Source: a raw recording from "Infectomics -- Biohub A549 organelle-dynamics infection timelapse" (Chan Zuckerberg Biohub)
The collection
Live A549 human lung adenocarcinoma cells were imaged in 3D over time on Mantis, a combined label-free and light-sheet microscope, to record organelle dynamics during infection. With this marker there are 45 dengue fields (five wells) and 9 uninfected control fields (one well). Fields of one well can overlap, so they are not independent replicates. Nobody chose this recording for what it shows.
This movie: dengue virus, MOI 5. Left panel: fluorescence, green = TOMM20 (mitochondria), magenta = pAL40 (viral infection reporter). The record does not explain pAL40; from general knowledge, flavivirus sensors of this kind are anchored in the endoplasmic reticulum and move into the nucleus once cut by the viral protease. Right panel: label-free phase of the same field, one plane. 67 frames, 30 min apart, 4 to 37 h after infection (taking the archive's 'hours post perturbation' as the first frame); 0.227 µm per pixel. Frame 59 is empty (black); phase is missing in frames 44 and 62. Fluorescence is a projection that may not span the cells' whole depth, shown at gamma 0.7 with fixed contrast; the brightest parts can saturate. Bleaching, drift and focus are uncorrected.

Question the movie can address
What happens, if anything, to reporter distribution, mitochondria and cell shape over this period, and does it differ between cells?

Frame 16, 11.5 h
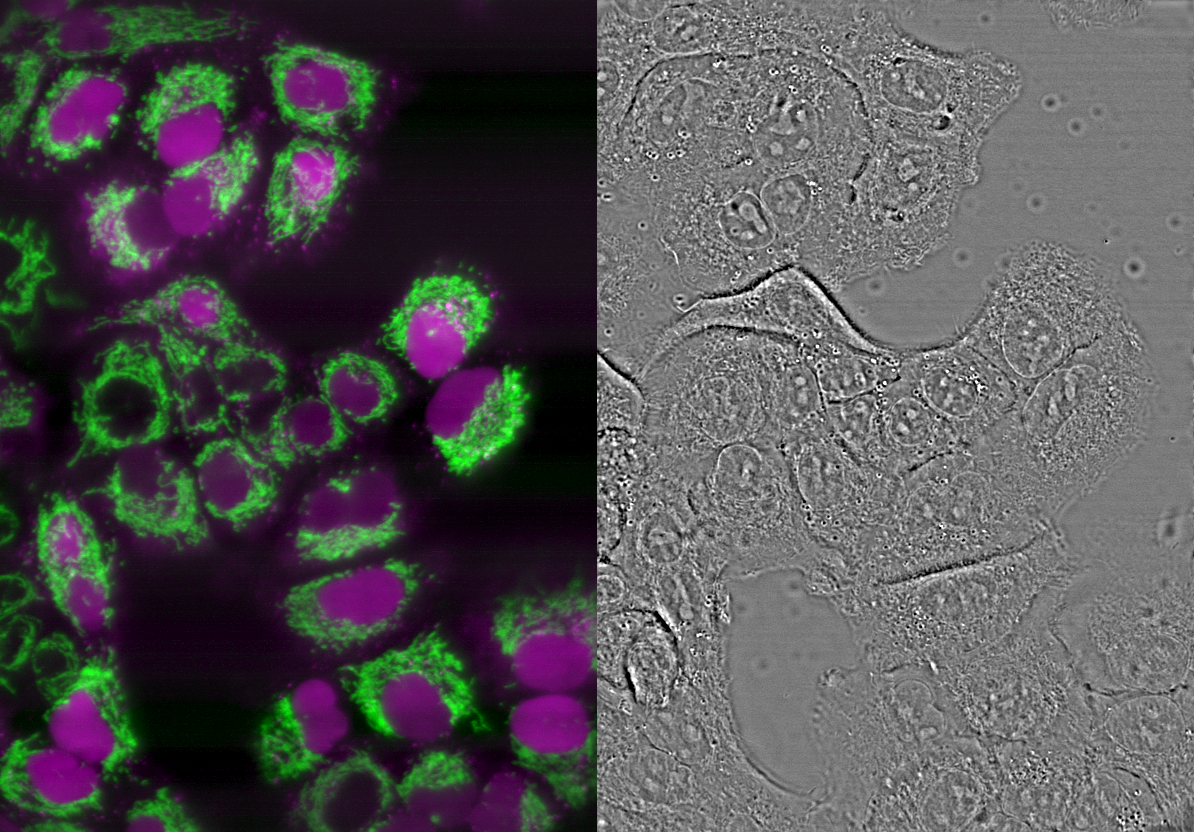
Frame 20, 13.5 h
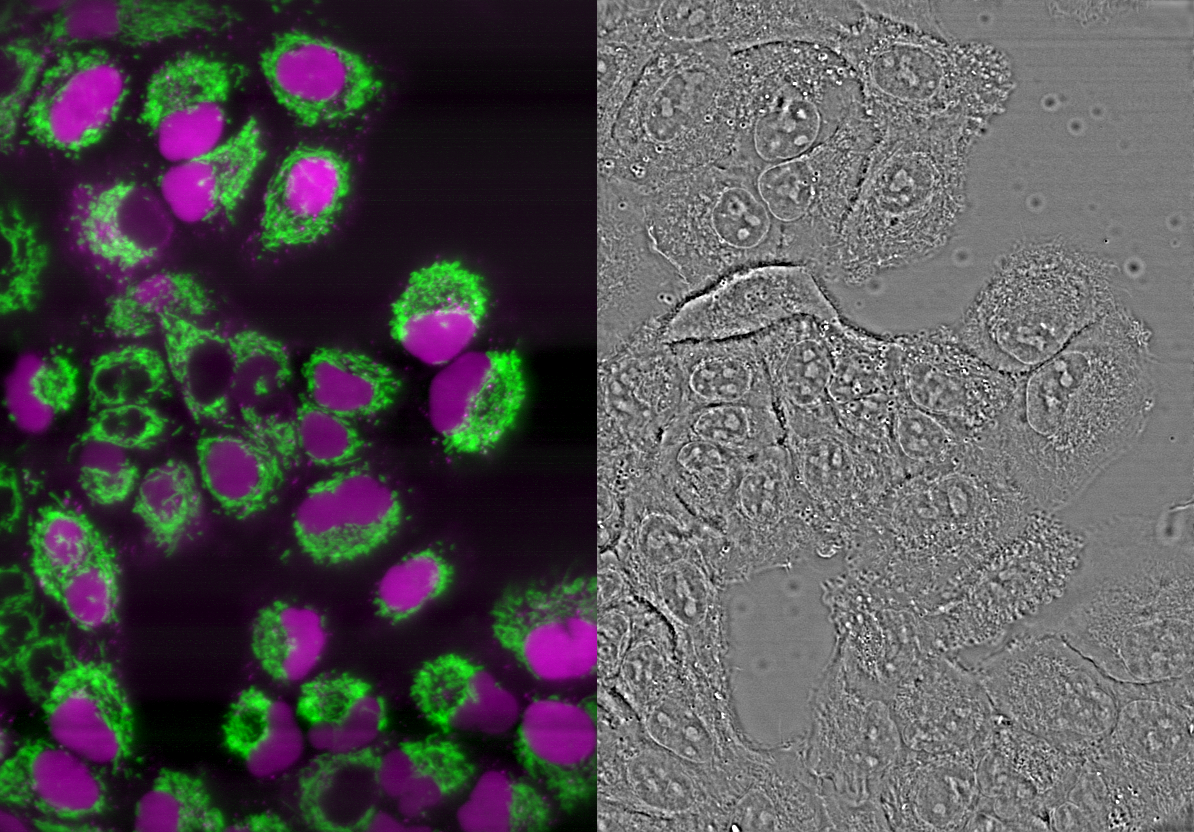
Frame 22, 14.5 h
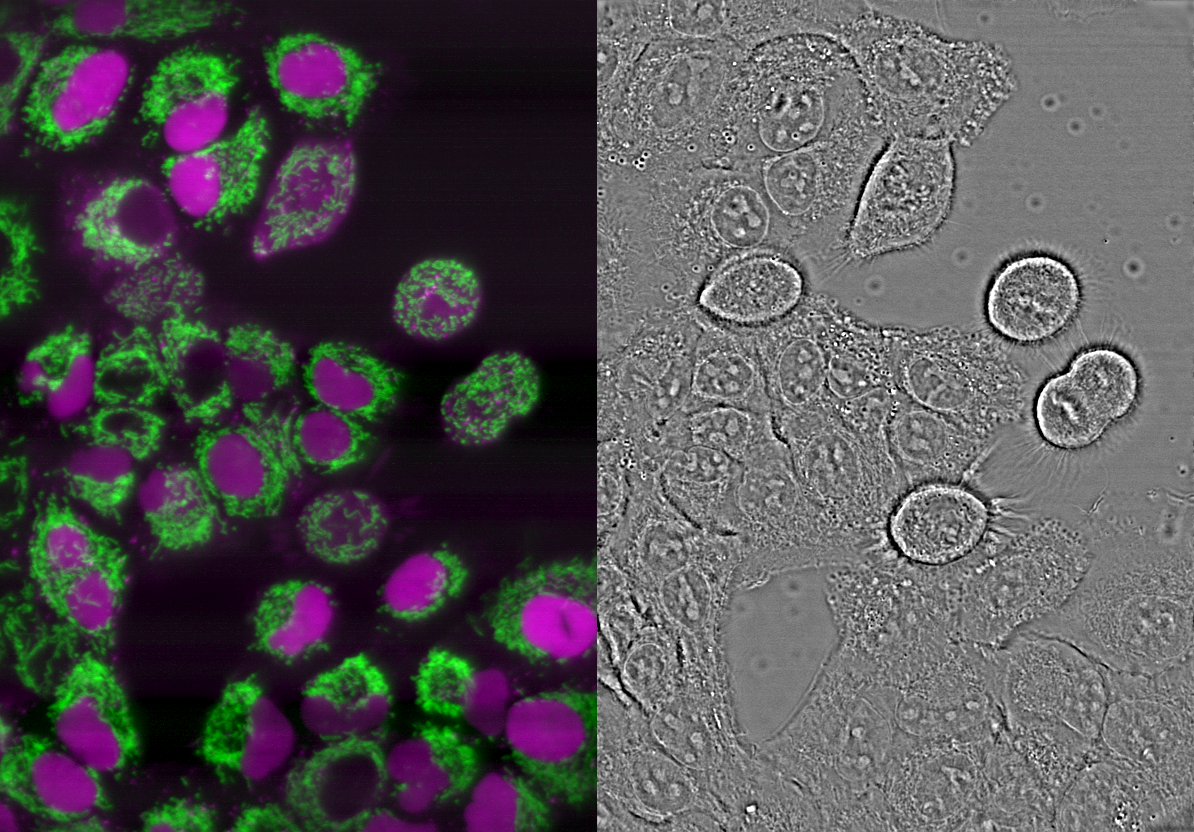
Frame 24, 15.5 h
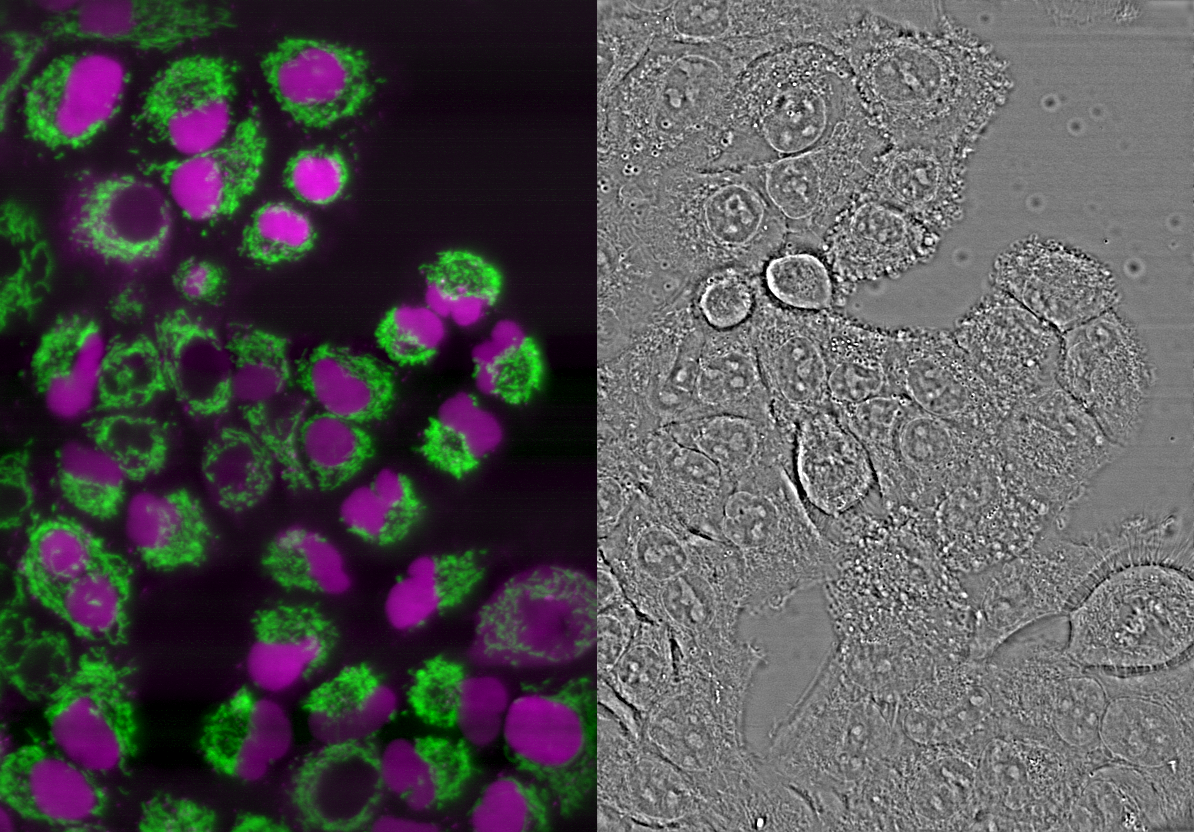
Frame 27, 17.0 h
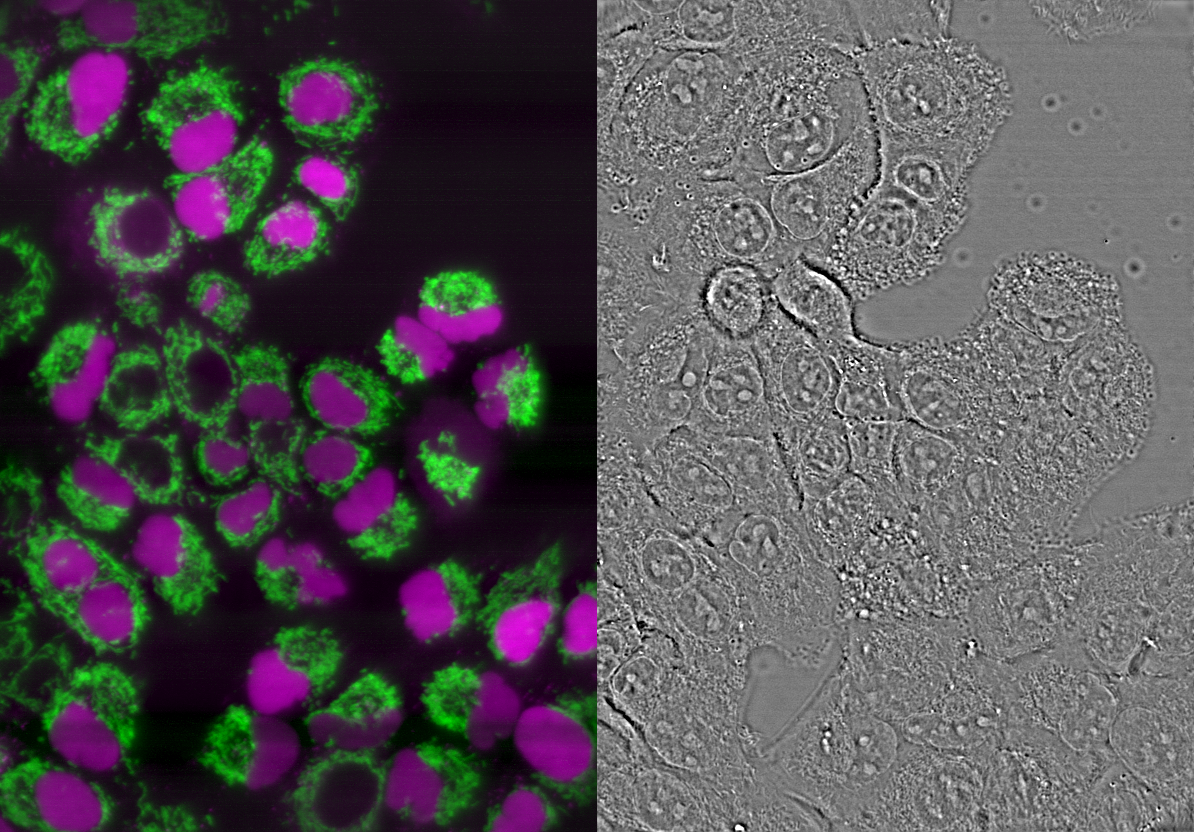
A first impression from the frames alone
The parent nucleus was already notched by mitochondria before the mitosis that gave two persistently misshapen daughters. Seen: from about 10.5 h (frame 14) a small mitochondrial cluster lies opposite the main crescent, and by 11.5 to 13.5 h the reporter-filled nucleus has a notch there. The cell divides at 14.5 to 15 h. One daughter becomes multi-lobed and budded, the other deeply cleft with mitochondria along the clefts, both to near the end. The summary suggested division as the trigger. The earlier notch suggests that something heritable, such as a second microtubule focus, a soft lamina or a perinuclear membrane mass, existed beforehand and passed to both daughters. That is inference from one lineage, and mitochondria lying over the nucleus in projection could mimic a notch.

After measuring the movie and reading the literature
Nucleus notched before division; inheritance not shown
In one dengue-infected cell the nucleus looked indented by cytoplasm and mitochondria before it divided into two misshapen daughters, but nine of fourteen other divisions also gave a misshapen daughter without needing such a deep notch, so nothing shows that the shape was inherited.

Three things could not be tested: whether the notch is a true indentation in depth, whether dengue causes the daughter shapes, and what presses on the nucleus. The test of inheritance that could be run gave mixed results.

What is seen. One large cell had a nuclear outline dented opposite its mitochondrial crescent before dividing. The dent appears at 7.5-8.5 h, is absent at 9-9.5 h, returns at 10-13 h and is shallow at 13.5 h. Label-free phase shows a two-lobed boundary. Reporter in the notch was 30 at 13 h, against 69 in the nucleus and 25 in the cytoplasm; at 12.5 and 13.5 h it was intermediate. Mitochondria over a smooth nucleus would not lower the reporter, so overlay is unlikely. The projection may still turn a shallow groove into a notch, and may add bends to other nuclei.

Its daughters became multi-lobed and cleft. The multi-lobed one was already slightly irregular when first seen. The cleft one began compact and largely recovered by 32-37 h.

Inheritance. Beyond this lineage, 9 of 14 hand-picked divisions gave at least one daughter below solidity 0.93, and 5 did not. The clearest smooth parent (0.98, well A4) gave daughters of 0.94 and 0.86. So a notched parent is not required. Solidity did not separate the notched parent from three neighbours that look smooth. Sisters were no more alike than random pairs, a weak test with 14 pairs. On the other side, in 12 lineages with clean parent outlines a less solid parent had a worse daughter (rho 0.70, p=0.011; 0.61 without this cell). With all 15 this faded (0.34, p=0.21). A shared infection state would produce the same pattern.

Division as trigger. In this movie 7 of 13 daughters were below 0.93, against 0 of 10 selected undivided nuclei at 18.5 h. Against that, one of those ten fell to 0.88-0.92 later, and some bent nuclei had no division traced. Division is therefore associated with misshape here, and is neither necessary nor sufficient.

Controls. Two uninfected fields of one well showed no multi-lobed daughters by eye but did show shallow dents, and outlining failed. No claim that dengue is the cause is made.

The explanation I favour, at about 55% and inferred, is that re-forming nuclei are indented by a one-sided perinuclear mass. Perinuclear gathering of ER by flaviviruses is published (PMC10754076), and deep nuclear indentation is known mechanics (PMC10308086). What remains is one real-looking notch, ordinary among misshapen nuclei, with no demonstrated inheritance.

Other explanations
1. Inherited factor (second microtubule focus, soft lamina, membrane mass), about 15%. For: one notched parent with two misshapen daughters; the clean-subset correlation. A second grooved parent (P8, slit at frames 20-23, which may be a fold) gave one measured daughter at 0.95-0.97 early, falling to 0.90-0.94 at frames 37-51, ambiguous. Against: the notch disappeared at frames 11-12; sisters do not match; smooth parents also give misshapen daughters.
2. Shared cell state (infection stage, spreading, ploidy) deforms parent and daughters alike, about 20%. It would explain the correlation; not tested.
3. Mitochondria lying over a smooth nucleus, under 5%: checks speak against it. A shallow surface groove rather than a through-notch stays open.
4. Missegregation or light damage, about 5%. The multi-lobed daughter was already 0.93 at its first frame, so a mitotic fault is possible for it; not tested.

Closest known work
Nearest opened: PMC10754076 (passages). Flavivirus gathers host ER into perinuclear main replication compartments, seen live and independent of microtubules. Same: a growing perinuclear mass in infected cells. Differs: the passages found by my words do not report nuclear shape or division. What is left as new is one pre-mitotic notch and a set of hand-picked misshapen post-mitotic nuclei, without a control rate.
PMC10308086 (opened, passages): nuclei round after mitosis accumulate deformations; excess lamina surface allows deep indentations. Same mechanics, no infection, no inheritance.
PMC9640912 (opened, passages): ER-cleavage reporter moving to the nucleus in dengue-infected U2OS. Same reporter principle; no nuclear shape in the passages found.
PMC10766649 (opened, passages): SUN2 and flavivirus cytoskeleton reorganisation; no nuclear deformation found by my words.
PMC4350100 (not opened, abstract): YB-1 loss gives nuclear lobulation at telophase through displaced microtubules; no infection.
PMC12863304 (not opened, abstract): paclitaxel gives interphase nuclear aberrations through SUN2; different trigger.

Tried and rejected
Automatic dark-nucleus outlines for controls and early parent frames leaked or failed, including the visible dent at frames 8-10 (the positive case), so their silence is not used as a negative. The few control values obtained (0.91-0.97) follow poor outlines. Plain thresholds fused touching daughters; replaced by watershed for P2, P3, Q1-Q3. P5 dB tracker jumped to a neighbour around frame 35; P8 dA's late values coincide with the same track and come from that neighbour. P6, Q3 and S3 had ragged or intensity-stepped outlines (P6 daughters too) and were dropped from the second correlation. Daughters and undivided nuclei were outlined at slightly different thresholds (0.6 or watershed vs 0.55) and different frames (21-30 vs 30).

